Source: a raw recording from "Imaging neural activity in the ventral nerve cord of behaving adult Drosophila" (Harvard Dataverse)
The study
The authors open the dorsal thorax of adult Drosophila so that neurons of the nerve cord and neck connective can be imaged by two-photon microscopy while the tethered fly moves its legs on an air-supported ball.

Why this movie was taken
It is one whole trial of many, collected to assess the functional properties of DNa01, a pair of descending neurons whose axons run to the leg neuromeres. Adult female; behaviour is spontaneous and the flow sensor shows no air puff. Left: x-z cross-section of the neck connective, 0.208 µm/px horizontally; vertical is depth, scale unknown, and optics elongate spots. Cyan is GCaMP6s (calcium), red is tdTomato (activity-independent), white is both. Cyan rising relative to red reports calcium; shifts or changes shared by both suggest tissue motion, which is not corrected. Spots are not individually identified and may include other axons; the fly's left and right are unrecorded. Right: simultaneous infrared side view; computed yellow marks pixels that moved; black where video is missing (it covers 0.8-245.4 s). 300 frames, 0.821 s apart, 0-245.4 s; each is a smoothed mean of 2 scans with one camera snapshot, so steps and walking direction are not resolved.

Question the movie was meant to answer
Does calcium in these axons change over the trial, and how, if at all, does it relate to the fly's movements?

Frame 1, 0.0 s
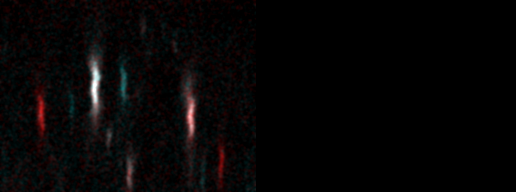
The neck connective carries descending axons from the brain to the nerve cord, and here the laser cuts across them, so each axon appears as a spot drawn out in depth by the optics. DNa01 is a pair of descending neurons, one per side, whose axons run to the leg neuromeres, where they can influence the circuits that move the legs. When such an axon fires, calcium enters through voltage-gated channels and GCaMP6s brightens, then decays over a second or more; tdTomato stays independent of activity. The trial asks whether GCaMP6s rises relative to tdTomato when the tethered fly spontaneously moves, and whether the two sides act together or separately.

At this moment, two prominent axons carrying both proteins lie well apart and are probably the DNa01 pair, though nothing identifies them. One has strong GCaMP6s as well as tdTomato; the other is weighted toward tdTomato. That could mean higher calcium in the first, but unequal expression or focus would look the same, so only changes over time can decide. Fainter profiles, some dominated by a single fluorophore, probably belong to other axons with uneven expression. Behaviour is unknown, because the camera record has not begun.

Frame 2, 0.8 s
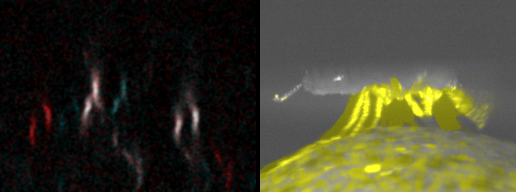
The fly is now moving its legs vigorously and the ball is probably turning beneath them, since movement is marked along several legs and over much of the ball's surface. The neck connective shifts at the same time. Nearly every axon profile, including those dominated by tdTomato or GCaMP6s, appears as two copies with a similar sideways and depth offset, as expected if the tissue moved several micrometres between the two averaged scans. No new axons have appeared, and the dimmer copies do not by themselves mean calcium fell. Leg and body effort probably tugs on the connective, though neck movement could do the same.

The two prominent axons now look more alike: the one weighted toward tdTomato has become whiter, while the other has lost some of its GCaMP6s excess. This could be a calcium rise in the first as the fly moves and a fall in the second, but motion and signal saturation make one step weak evidence. Because the first frame lacks video, movement onset is also unknown.

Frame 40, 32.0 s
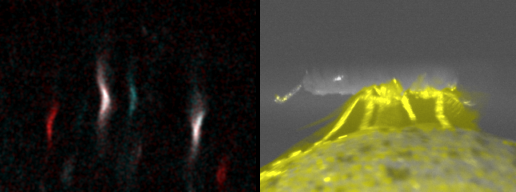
The two putative DNa01 axons raise and lower calcium on separate schedules while the fly walks, then lose it together when the fly stops. At 5.7 s GCaMP6s clearly exceeds tdTomato only in the axon farther from the GCaMP6s-dominated profile. By 11.5 s its partner has risen too, and both remain high at 16.4 s. At 21.3 s the partner is still high while the first axon has fallen back, though it recovers to a clear excess by 27.9 s.

The fly then stops: from 29.5 to 30.4 s the walking legs rest on a still ball, and both axons fall below balance within about two seconds. Stepping has resumed by 31.2 s, but at 32.0 s both are still slightly low, near their balance at 0.8 s. An earlier break at 3.3 s, with only the forelegs moving, is too brief to lower calcium visibly.

Firing probably drives these swings, because connective motion should not change the two axons' ratios at different times. The shared fall suggests that both cells lose drive when walking ceases, while the separate timing during walking needs side-specific input. In other studies DNa01 activity predicts turns toward its own side (PMC12279373, PMC12778575); unequal drive during turns is a plausible cause here, but turning is not resolved.

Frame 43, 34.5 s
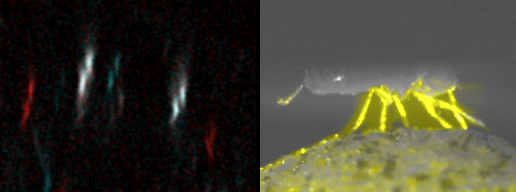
Both putative DNa01 axons raise calcium almost together as the fly gets back into its walk, so the separate schedules seen earlier are not a fixed rule. At 32.0 s each was weighted slightly toward tdTomato; by 32.8 s GCaMP6s has gained on tdTomato in both, and the excess is clear at 33.7 s and still present at 34.5 s. The rise fits a bout of firing in both cells, probably from brain input shared by the pair. The tdTomato-dominated profiles do not gain GCaMP6s.

The connective shifts strongly, splitting profiles into paired copies, but both copies of each putative DNa01 axon carry the GCaMP6s gain at 33.7 s, so motion is a poor explanation.

The legs had been stepping again for only about a second before 32.0 s, after the stop at 29.5-30.4 s, and they keep moving through the rise. The joint rise therefore most simply accompanies the return of walking. Calcium becomes visible after the legs start, but GCaMP6s rises slowly, so firing could have begun with the first steps or before them.

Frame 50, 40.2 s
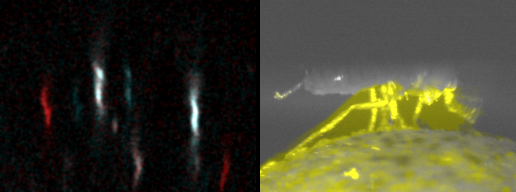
The putative DNa01 pair separates briefly, then raises calcium together again. After the joint rise, both axons drift back toward balance by 35.3 s. At 36.1 s the axon beside the GCaMP6s-dominated profile is weighted slightly toward tdTomato, while its partner is still richer in GCaMP6s. The first axon then recovers, and by 39.4-40.2 s GCaMP6s exceeds tdTomato in both, more strongly in the partner. Firing probably eased more in one cell before both were driven again, so shared and side-specific input may combine. The tdTomato-dominated profiles show no such swing. Deeper, faint profiles come and go as the connective shifts, so they probably move through the imaging plane rather than become active.

The fly walks throughout, its legs passing from a gathered stance to a long stride, with a hind leg stretched far behind the body at 40.2 s while a foreleg swings ahead. Movement of the ball slackens at 35.3 s and surges at 36.1 s. That surge coincides with the unequal phase, which would suit a turn, but the later joint rise comes with similar stepping, so neither pattern maps simply onto leg activity.

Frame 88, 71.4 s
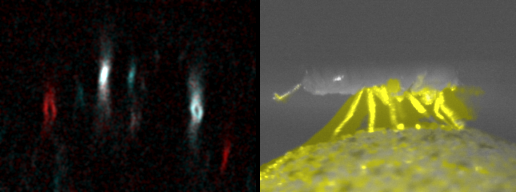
Both putative DNa01 axons hold raised calcium through long, unbroken walking, with one temporary parting. GCaMP6s exceeds tdTomato in both for most of 41-58 s, though the axon farther from the GCaMP6s-dominated profile dips almost to balance around 47 s. The main split comes at 59.9-64.0 s: the farther axon is at its strongest, while its partner beside that profile falls back to near balance. By 65-70.6 s the partner has regained a clear excess, and at 71.4 s it is still slightly above balance. The farther axon's excess is unlikely to be just higher GCaMP6s expression, since this axon was below balance at 32.0 s. Sustained or repeated firing in both cells, with drive to one weakening for about five seconds, is probable.

Doubled and ring-like profiles reflect connective motion, and both copies of each axon agree in balance. The tdTomato-dominated profiles gain no GCaMP6s.

The legs and ball move throughout. A hind leg is stretched far behind the body in some frames, as at 55.8 s, and the legs are gathered in others, as at 45.1 s, yet calcium stays high. Calcium therefore does not follow leg posture; steering could explain the temporary imbalance, but turning is unresolved.

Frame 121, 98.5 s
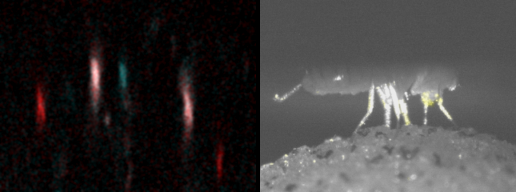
The fly has come to its first long rest, and both putative DNa01 axons are losing calcium. The legs and ball are already still at 97.7 s, when both axons sit modestly below balance; at 98.5 s both are clearly weighted toward tdTomato, with only slight movement left around the forelegs and head. The neighbouring GCaMP6s-dominated profile keeps its signal, so a general loss of GCaMP6s detection is unlikely. Firing in both cells probably eased as walking ceased; in recordings from other flies DNa01 hyperpolarizes when the fly briefly stops (PMC12279373). The profiles are also single again, supporting the idea that body effort shakes the connective.

Before this, the axon beside that profile fell far below balance around 77 s while its partner stayed high, although the fly kept walking. The partner dipped at about 81 s, and both were up by 84.6 s. A stop of about a second at 86.2 s was followed by a joint dip at 87.0 s, and walking then brought both back by 89.5 s. Movement therefore permits high calcium without guaranteeing it in each cell, whereas both stops lower calcium in the pair.

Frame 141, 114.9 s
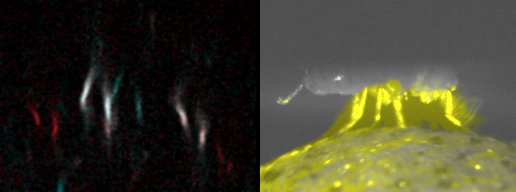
The putative DNa01 axons lose calcium when the fly stops walking and regain it when walking resumes, so the link seen at the earlier stops repeats. While the fly stands at 101.0 s, both axons fall further toward tdTomato, most in the one farther from the GCaMP6s-dominated profile. At 104.2 s the legs and ball move, and only the axon beside that profile has recovered. By 106.7 s the ball is still again and both are low.

That second pause is informative: the forelegs sweep ahead of the head, probably grooming, while the other legs stay planted. DNa01 firing therefore seems to follow walking drive rather than leg movement in general.

When vigorous stepping returns, the farther axon leads at 109.2 s, and both are near balance at 112.4 s. By 114.9 s the lead has passed back to the nearer axon, which holds an excess while the farther one has slipped below balance. The leading side thus switches between bouts and within one, as different turns could produce, though turning is unresolved. The tdTomato-dominated profiles never gain GCaMP6s, and both copies of each shifted axon broadly agree, arguing against motion.

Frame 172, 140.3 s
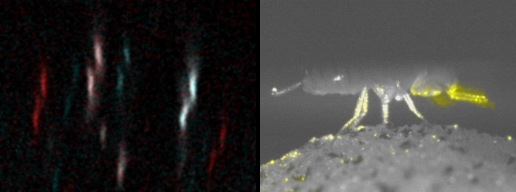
The putative DNa01 pair loses calcium together during another stand, then alternates sides while the fly walks. At 119.0 s the legs are planted, the ball is still and both axons are weighted toward tdTomato. Walking resumes at about 120.7 s; by 123.1 s the axon beside the GCaMP6s-dominated profile is back at balance, while the farther one has recovered only part of the way. The farther axon is then strongly raised at 128.0-132.1 s, while its partner slips back toward tdTomato. At 136.2 s the balance is reversed, and by 139.5 s it has reversed again. The tdTomato-dominated profiles do not follow, so side-specific firing, perhaps tied to turns, is the likely cause.

At 140.3 s the forelegs are stretched ahead of the head, probably grooming, over a still ball, and the farther axon is still high. All the legs had been stepping less than a second earlier, at 139.5 s, when this axon was at its peak. Its signal is therefore most simply slow decay after walking, and it gives no clear sign of firing during the foreleg movement.

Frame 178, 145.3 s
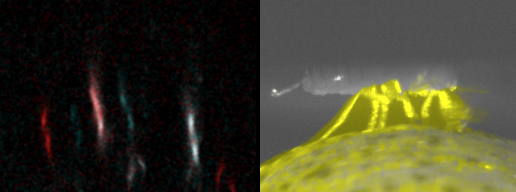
The raised calcium in the putative DNa01 axon farther from the GCaMP6s-dominated profile drains away while the fly stands, then returns once the fly walks. This axon falls from a clear GCaMP6s excess at 140.3 s to a little below balance at 142.0 s and a tdTomato weighting by 142.8 s, and its already lower partner declines in parallel. The forelegs move under the head until about 142 s and then rest too, while the other legs stay planted on a still ball. Decay over about two seconds fits GCaMP6s reporting firing that had already stopped, so the high signal at 140.3 s was probably left over from the last steps, and foreleg movement alone does not sustain it.

At 143.6 s all the legs begin to move with both axons still low; the farther axon recovers at 144.4 s and slightly exceeds balance at 145.3 s as the ball turns. Its partner regains only a little, so drive is again one-sided. Calcium becomes visible after movement starts, but the indicator's slow rise could hide earlier firing.

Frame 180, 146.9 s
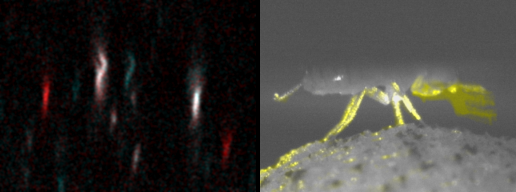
The putative DNa01 axon beside the GCaMP6s-dominated profile closes most of the gap to its partner just as the fly's brief walking bout ends. This axon is clearly weighted toward tdTomato at 145.3 s. By 146.1 s it has gained GCaMP6s in both of its motion-doubled copies, and at 146.9 s it is only modestly below balance. The farther axon stays near balance, while the tdTomato-dominated profiles gain nothing. One-sided drive has therefore become more even, probably because the second cell fired later in the bout.

Ball movement weakens at 146.1 s with the legs still moving. By 146.9 s it has nearly stopped, the middle and hind legs are planted, and the forelegs are stretched ahead of the head, perhaps to groom. Calcium has not fallen clearly in either axon, but GCaMP6s decays too slowly to show whether firing continues into this foreleg movement or has just stopped. If walking drive is what matters, both should fade over the next seconds.

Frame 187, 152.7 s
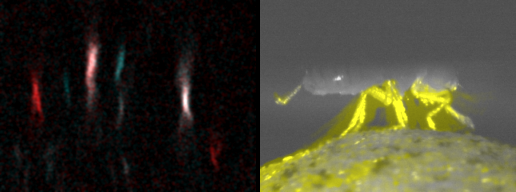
Both putative DNa01 axons lose calcium while the fly moves only its forelegs, as predicted if walking drive is what matters. From 147.7 to 151.0 s the forelegs stretch ahead and then work around the head, probably grooming, while the other legs stay planted on a still ball. GCaMP6s falls gradually relative to tdTomato in both axons, leaving each clearly weighted toward tdTomato by 149.4-151.0 s. This slow, shared decline fits calcium clearing after firing in both cells had eased. The neighbouring GCaMP6s-dominated profile persists, so lost detection is unlikely, and the signal at 146.9 s was probably left over from walking.

At 151.8 s all the legs and the ball move vigorously and the connective shifts enough to double the profiles, yet both axons remain low. By 152.7 s both have gained GCaMP6s by similar amounts. The axon farther from that profile is closer to balance, but it also started the bout less depleted, so the difference says little about unequal drive. Indicator lag still hides whether firing precedes the first step.

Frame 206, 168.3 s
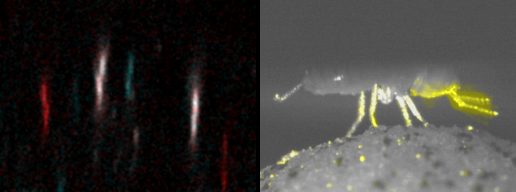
The putative DNa01 pair goes through another cycle of calcium rising with walking and draining at rest, with the sides often out of step. As the fly walks at 155.1 s, GCaMP6s gains only in the axon beside the GCaMP6s-dominated profile, while its partner has slipped toward tdTomato; both copies of each axon agree despite a large tissue shift. By 157.6 s both show an excess, but the sharing is brief: the partner is below balance again at 158.5 s while the fly still steps and the nearer axon stays high.

The fly then stands almost motionless. At 160.9 s the nearer axon is just below balance and its partner well below it; by 163.3 s both are weighted toward tdTomato, the partner more strongly. Firing probably eased first in the partner, before the stop, and in the nearer cell at about the time the legs came to rest.

Vigorous stepping from 164 s again accompanies a lead by the nearer axon, which then fades by 168.3 s as its partner approaches balance. The forelegs are now stretched ahead over a still ball, but all the legs were stepping at 167.5 s, so the partner's calcium most simply reflects those last steps.

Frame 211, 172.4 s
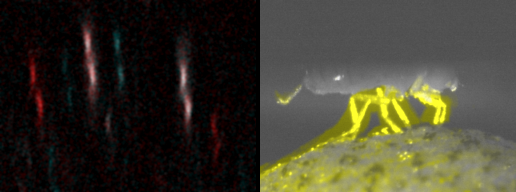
Both putative DNa01 axons again lose calcium while the fly moves only its forelegs, then begin to regain it once walking resumes. From 169.1 to 170.7 s the forelegs sweep ahead of and beneath the head, probably grooming, while the other legs stay planted on a still ball. GCaMP6s falls steadily in both axons, from a little below balance to a clear tdTomato weighting, while the neighbouring GCaMP6s-dominated profile persists. The partner's signal at 168.3 s was therefore probably left over from late steps; foreleg movement does not sustain it. This is the third such decline, strengthening the distinction between walking and foreleg movement.

At 171.5 s all the legs and the ball move vigorously, yet both axons remain below balance, with only a slight recovery. By 172.4 s the axon farther from that profile is partway back to balance, while the nearer one lags slightly. Drive may again be unequal, perhaps during a turn, but the difference is small. Indicator lag could still hide firing at or before the first step.

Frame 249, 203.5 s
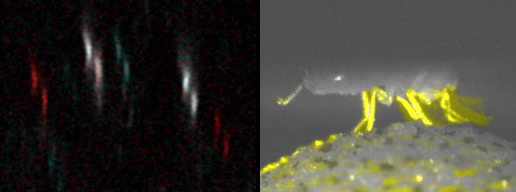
The putative DNa01 pair rises unequally while the fly walks, then drains to a very low level in the longest stand so far and recovers in the next bout. From 174 to 176.5 s the axon farther from the GCaMP6s-dominated profile holds a clear GCaMP6s excess while its partner stays below balance; at 177.3 s the two meet near balance as stepping slackens. A stop at 178.2 s lowers both, and when the fly walks again only the farther axon regains an excess, still clear at 183.0 s. Drive is therefore probably stronger on one side across this stretch.

The fly is then still for about eight seconds, 187-194.6 s, in almost the same stance, with slight movement only beneath the head, perhaps of the mouthparts. Both axons sink toward tdTomato and level off by about 191-193 s, while the neighbouring GCaMP6s-dominated profile persists. Firing has probably fallen to a low level, and this small head movement does not restore it.

Vigorous stepping from 196 s is followed by slow recovery of both axons, to below balance at 198.6 s and to balance by 200 s. By 202.7-203.5 s the farther axon leads again, modestly, despite connective motion. Walking state thus explains the shared swings; the side difference may reflect turning, still unresolved.

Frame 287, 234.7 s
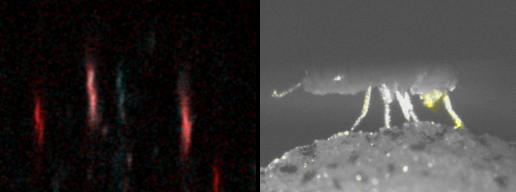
The putative DNa01 pair goes through several short rounds of walking and standing, and within one of them the leading side reverses. A pause at 204.4-205.2 s lowers both axons, and at 208.5 s, early in the next bout, they are still below balance. The axon farther from the GCaMP6s-dominated profile then peaks in clear excess at 211.8 s while its partner stays below balance, and by 214.2 s both are modestly low. From 215.9 to 220 s the legs are planted on a still ball and both drain, but the farther axon levels off while its partner keeps falling, so some firing may continue in that cell at rest.

When walking returns, GCaMP6s exceeds tdTomato only in the farther axon, as at 224.1 s. The lead passes over at about 227 s, and by 229.8 s the partner is slightly above balance with the farther axon below it. Such a reversal suits firing that alternates between sides, perhaps with opposite turns, still unresolved; the tdTomato-dominated profiles do not follow.

The forelegs stretch ahead over a nearly still ball at 230.6 s, and by 234.7 s the fly stands, with slight movement only at the mouthparts and a foreleg. Both axons have lost calcium, the farther one most, while the GCaMP6s-dominated profile persists, though dimmer. Firing has probably eased in both cells.

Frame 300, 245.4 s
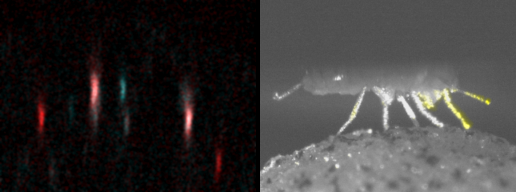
The putative DNa01 pair closes the trial with one more full cycle: low at rest, recovering with walking, draining during foreleg movement. At 236.4 s the fly is almost motionless and both axons are strongly weighted toward tdTomato. Vigorous stepping at 238.0 s brings only the axon farther from the GCaMP6s-dominated profile partway back; its partner still lags at 239.7 s. The farther axon reaches a clear excess at 241.4 s, and by 242.1 s the partner has almost caught up.

By then the ball has stopped and the forelegs are stretched ahead, probably grooming. They keep moving to 245.4 s over planted middle and hind legs, yet GCaMP6s falls in both axons while the GCaMP6s-dominated profile persists. This fourth such decline suggests the signal at 242.1 s was mostly left over from walking.

Across the trial, calcium does change: both axons tend to share the walking state, while their differences suggest side-specific drive, perhaps for turning. Axon identity, turning and whether firing precedes stepping remain unresolved.

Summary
DNa01 is a pair of descending neurons that carry brain commands to the leg neuromeres. Firing admits calcium, which GCaMP6s reports against tdTomato. Two axons carrying both proteins, probably the DNa01 pair, changed repeatedly while their tdTomato stayed steady. The tdTomato-dominated profiles gained no GCaMP6s, but they carry too little to report calcium; the GCaMP6s-dominated profile, equally bright in walking and standing, is the better control for detection.

The fly walked for most of the first 97 s, with short stops at 29.5-30.4 and 86.2 s, and both axons dipped at each stop. Both were high through much of 33-73 s; the axon beside the GCaMP6s-dominated profile fell behind its partner at 59.9-64.0 and 75.5-78 s. From 97.7 s, walking alternated with standing, and both axons drained in every long stand (97.7-101.8, 116.6-119.9, 160.9-163.3, 187-194.6, 215.9-220, 232-236.4 s). Walking brought recovery, often unequal, with the lead reversing between 132.1 and 134.6 s and at about 227 s. During foreleg movement over a still ball, probably grooming, calcium drained as fast as in quiet standing (time constant about 4-5 s). Shared walking-related drive plus side-specific drive would explain this pattern.

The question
Answered in part. Calcium clearly changes, and it follows walking: GCaMP6s relative to tdTomato averages 0.92 and 1.03 in the two axons while the ball moves and 0.60 in both while it is still. The summed signal follows ball movement with a lag of about 0.8-1.6 s (correlation 0.78, against at most 0.32 for time-shifted movement). Sampled walking with both axons low falls almost entirely in the first few seconds of a bout, as slow indicator rise predicts. Walking does not set the level of each axon, since one is often high while the other is low. Separate timing, agreement between doubled copies and steady tdTomato argue against motion alone. In other work DNa01 hyperpolarizes when the fly stops, and its activity predicts turns toward its own side (PMC12279373, PMC12778575), which fits both patterns. Axon identity, turning, cause and whether firing precedes steps remain unanswered.

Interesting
1. Foreleg movement did not sustain calcium in four episodes (140.3-142.0, 147.7-151.0, 168.3-170.7, 242.1-245.4 s). DNa01 may be recruited for walking but not grooming. Confidence is moderate, as grooming is inferred. Test with tracked legs and dust-evoked grooming.

2. Both axons were still low in the first frames of many bouts (102.5, 151.8, 171.5, 196.1 s), which could mean DNa01 adjusts walking rather than starts it. Confidence is low: GCaMP6s rises slowly, in another trial of this fly the farther axon climbed over about 3 s while the fly stood before walking, and activating DNa01 raises locomotor activity overall (PMC6031430). Test with electrophysiology at walking onset, and by silencing DNa01.

3. The farther axon was clearly the higher one in about half of the walking frames and the nearer in about a sixth, with almost the same proportions in another trial of this fly. This could reflect a turning preference, or unequal expression or focus. Confidence is low. Test with ball rotation recorded across many flies, with known sides and calibrated GCaMP6s responses.

